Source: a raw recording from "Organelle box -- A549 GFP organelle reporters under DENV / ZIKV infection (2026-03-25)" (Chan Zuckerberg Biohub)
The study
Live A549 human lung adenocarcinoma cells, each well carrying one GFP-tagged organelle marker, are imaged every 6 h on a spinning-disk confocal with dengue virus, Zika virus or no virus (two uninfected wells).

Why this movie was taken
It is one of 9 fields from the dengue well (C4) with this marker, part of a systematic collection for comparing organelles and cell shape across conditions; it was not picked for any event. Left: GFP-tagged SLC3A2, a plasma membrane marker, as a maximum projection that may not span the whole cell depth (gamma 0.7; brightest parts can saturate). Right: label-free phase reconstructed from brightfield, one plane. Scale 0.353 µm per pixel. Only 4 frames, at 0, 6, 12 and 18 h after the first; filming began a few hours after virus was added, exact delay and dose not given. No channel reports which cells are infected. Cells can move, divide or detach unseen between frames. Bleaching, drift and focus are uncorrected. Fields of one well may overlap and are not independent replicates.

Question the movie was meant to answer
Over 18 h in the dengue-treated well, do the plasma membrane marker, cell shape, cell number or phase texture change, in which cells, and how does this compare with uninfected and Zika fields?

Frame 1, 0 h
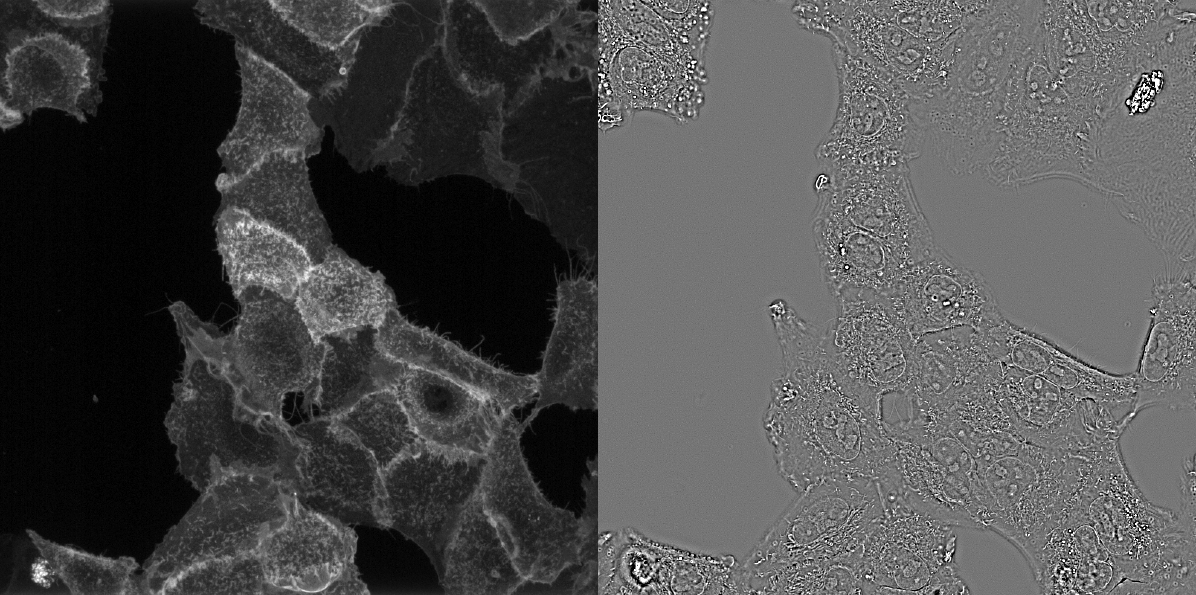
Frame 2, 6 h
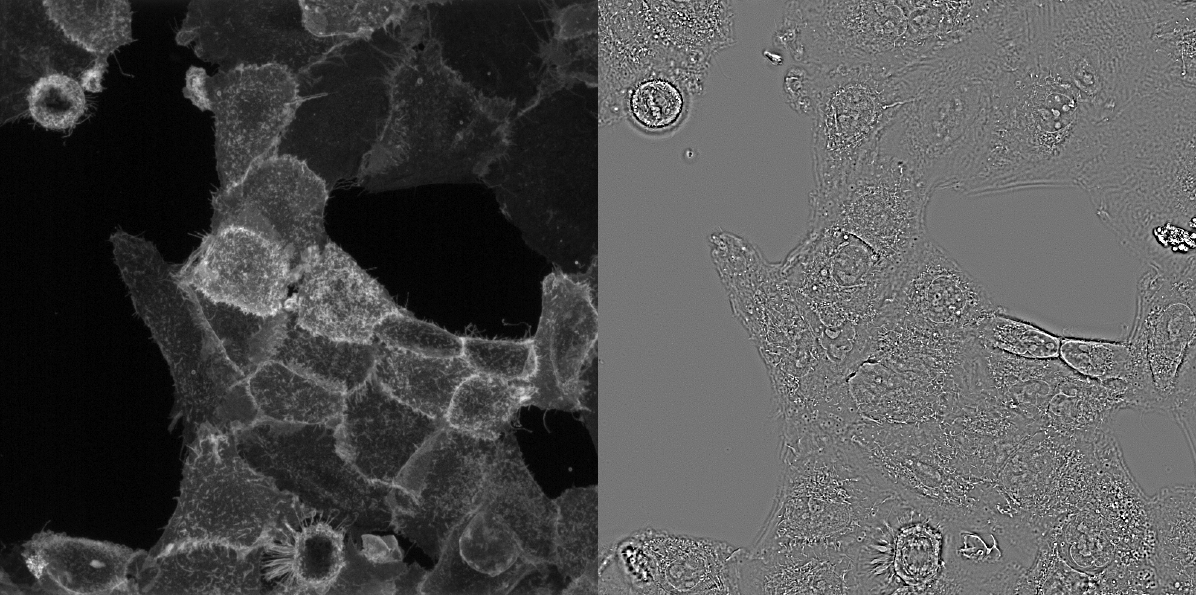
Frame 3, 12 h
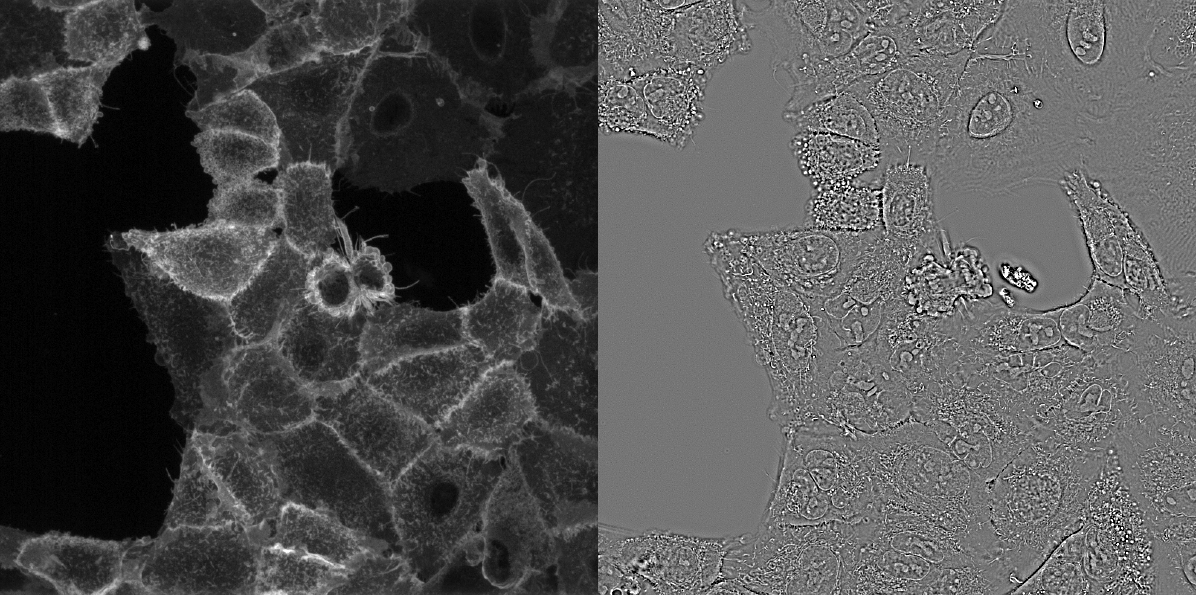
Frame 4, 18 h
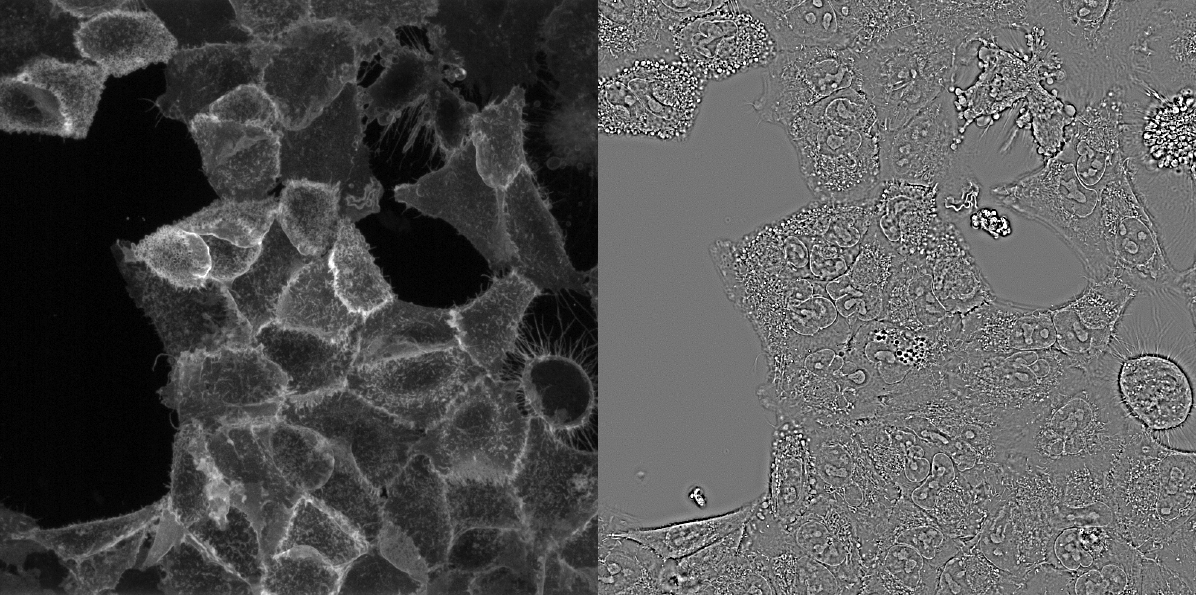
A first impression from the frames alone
The free edge stalls while cells keep dividing and start to overlap. The sheet seems to switch from spreading to piling up. A cell pushed a broad protrusion onto bare substrate by 6 h, but the front stands in almost the same place at 12 and 18 h although bare substrate remains. Cells behind it become smaller and overlap. My notes give covered area of 63, 72, 78 and 79%, with nuclei rising from about 30 to 50 by eye. Over the last interval coverage gained 7 to 10 points in the uninfected fields and at most 2 in the two dengue fields. Proliferation continues without outward spreading, so motility, adhesion or lamellipodial extension may fail before division does. SLC3A2 is known to support integrin signalling, but its surface signal does not fall here, so a simple loss of the protein is not favoured. Collapse of broad cells also lowers coverage, so front position is the better test.

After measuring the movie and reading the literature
Part of a sheet edge pauses; controls do too
In one dengue-treated field about 90 µm of a cell-sheet edge stood almost still from 6 to 18 h while cell number rose, but the edge above and below it advanced and all three virus-free fields showed similar local pauses, so this is most likely ordinary edge variation.

The tests came out mostly against the idea that this sheet stops spreading before it stops dividing. A stretch of edge does pause, but uninfected edges pause as often, and the cause was not testable: infected cells, actin and adhesions are not marked, and frames are 6 h apart.

What is seen. Along about 92 µm of edge facing the large gap, the border advances 11 µm by 6 h and then only 1.5 and 0.3 µm. The phase channel agrees, 1.8 and 1.1 µm, so the fluorescence projection did not create it, and drift is small. My single by-eye count of nuclei rises from about 32 to 54. Division and inflow were not separated.

It is only part of the front. The stretch above advances in every interval in both channels, the bottom edge gains ground at 18 h, and part of the paused stretch had hardly moved from the start.

The reader's own refuting test was run. In 90-µm windows followed from 6 to 18 h, pauses occurred in 8/42, 4/37 and 18/76 windows in three dengue fields and in 15/81, 20/66 and 7/42 in three uninfected fields (one control's identity is inferred). Windows overlap, so these are descriptive. One uninfected group keeps its outer border while its cells divide, and overlapping cells occur without virus. The plainest reading is ordinary edge variation with crowding.

A weaker difference remains. With all edge counted, dengue fields advance less than controls in the last interval at five of six mask settings. Part of this is shrinkage or loss of broad dim cells, and some is dim membrane crossing a threshold. With edge near large losses left out, DENV_6 and DENV_4 stay slow, but the main movie gives 3.1-4.4 µm in four of six masks, within the control range, and 1.8-1.9 µm in the other two. The coverage plateau is also weaker in phase. Window medians place one control below the main movie. Thus late slowing is clear in 2 of 3 dengue fields from one well, which cannot separate virus from well or geometry. Zika closes to 100%, leaving no edge to test.

No paper accompanies the data. The nearest opened is impedance work on Zika-infected A549, declining from about 24 h as cells round up. What would be new, a dengue effect on edge advance, is not established here.

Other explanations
1. Virus-linked failure of spreading before division: about 12% for the featured edge, about 30% as a contributor to slow edges in DENV_6 and DENV_4. For: those two fields stay slow in every mask (0.0-1.2 and 1.7-2.6 µm in the last interval, collapse excluded). Against: DENV_7 gives 3.1, 3.2, 3.8 and 4.4 µm in four of six masks, within the control range (2.4-6.7); local pauses equal in controls; one dengue well; infection unmarked.
2. Shrinking, dying or very dim broad cells lower coverage. Well supported for DENV_7's coverage plateau (about 55%): losses over 100 µm² total about 960 µm² in DENV_7 and 905 µm² in DENV_6 at 12-18 h, and the plateau weakens in phase. Some loss is dim membrane below threshold, i.e. a mask artefact. It does not explain the left-edge pause, where there is no such loss.
3. Well, seeding or edge-geometry difference: cannot be excluded for any dengue-control contrast, at least 20%.
4. Drift, focus or projection as the cause of the pause: under 5%; two channels agree and nearby stretches move.
5. Loss of SLC3A2: not favoured; GFP median and 95th percentile do not fall, though coverage confounds the median.

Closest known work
Nearest opened: PMC9431523 (passages read), Zika on A549 by electrical impedance; controls rise with proliferation to a plateau while infected wells begin to decline at about 24 h through rounding and later detach. Same: A549, flavivirus, growth or coverage over time. Different: Zika, population signal, no front position. Left as new: only a possible late slowing of edge advance in two dengue fields, not established.
PMC7498264 (passages read): MDCK sheets advance at an edge speed largely independent of density and size, slower at high curvature. No virus; millimetre sheets, so it limits but does not exclude a crowding account in these small A549 patches.
PMC10766649 (passages read): Zika gathers F-actin, tubulin and vimentin around the nucleus at 24 h; a possible mechanism, in Huh7, no edge motility in passages read.
PMC4960520 (passages read): dengue induces interferon-lambda in A549 and raises dendritic-cell migration; other cell, opposite direction.
Not opened, abstracts only: PMC5427823, dengue increases microglial migration; PMC4208362, front position depends on motility and proliferation; PMC3879186, CD98hc and integrins.
No paper found on dengue stalling an epithelial edge.

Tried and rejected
My earlier draft claimed that all 3 of 3 dengue fields slow even apart from collapse. Rerunning with three more GFP thresholds and two phase masks showed that this fails for the main movie, so the claim was narrowed to 2 of 3.
Window medians of last-interval displacement give weak contrast: dengue 2.0, -1.1, 1.4; uninfected 2.6, 1.7, 4.5 µm, so un2_5 lies below DENV_7.
Phase-image correlation for drift gave large random shifts and was dropped.
Windows overlap and fields may too, so no p value was computed.
Tests the claim needs and that could not be run: all nine dengue fields and further wells, infection label, actin or adhesion marker, frames every few minutes, tracked divisions. Automatic nucleus counts were not attempted.
'other10' could not be shown by view_frames but was read by script.

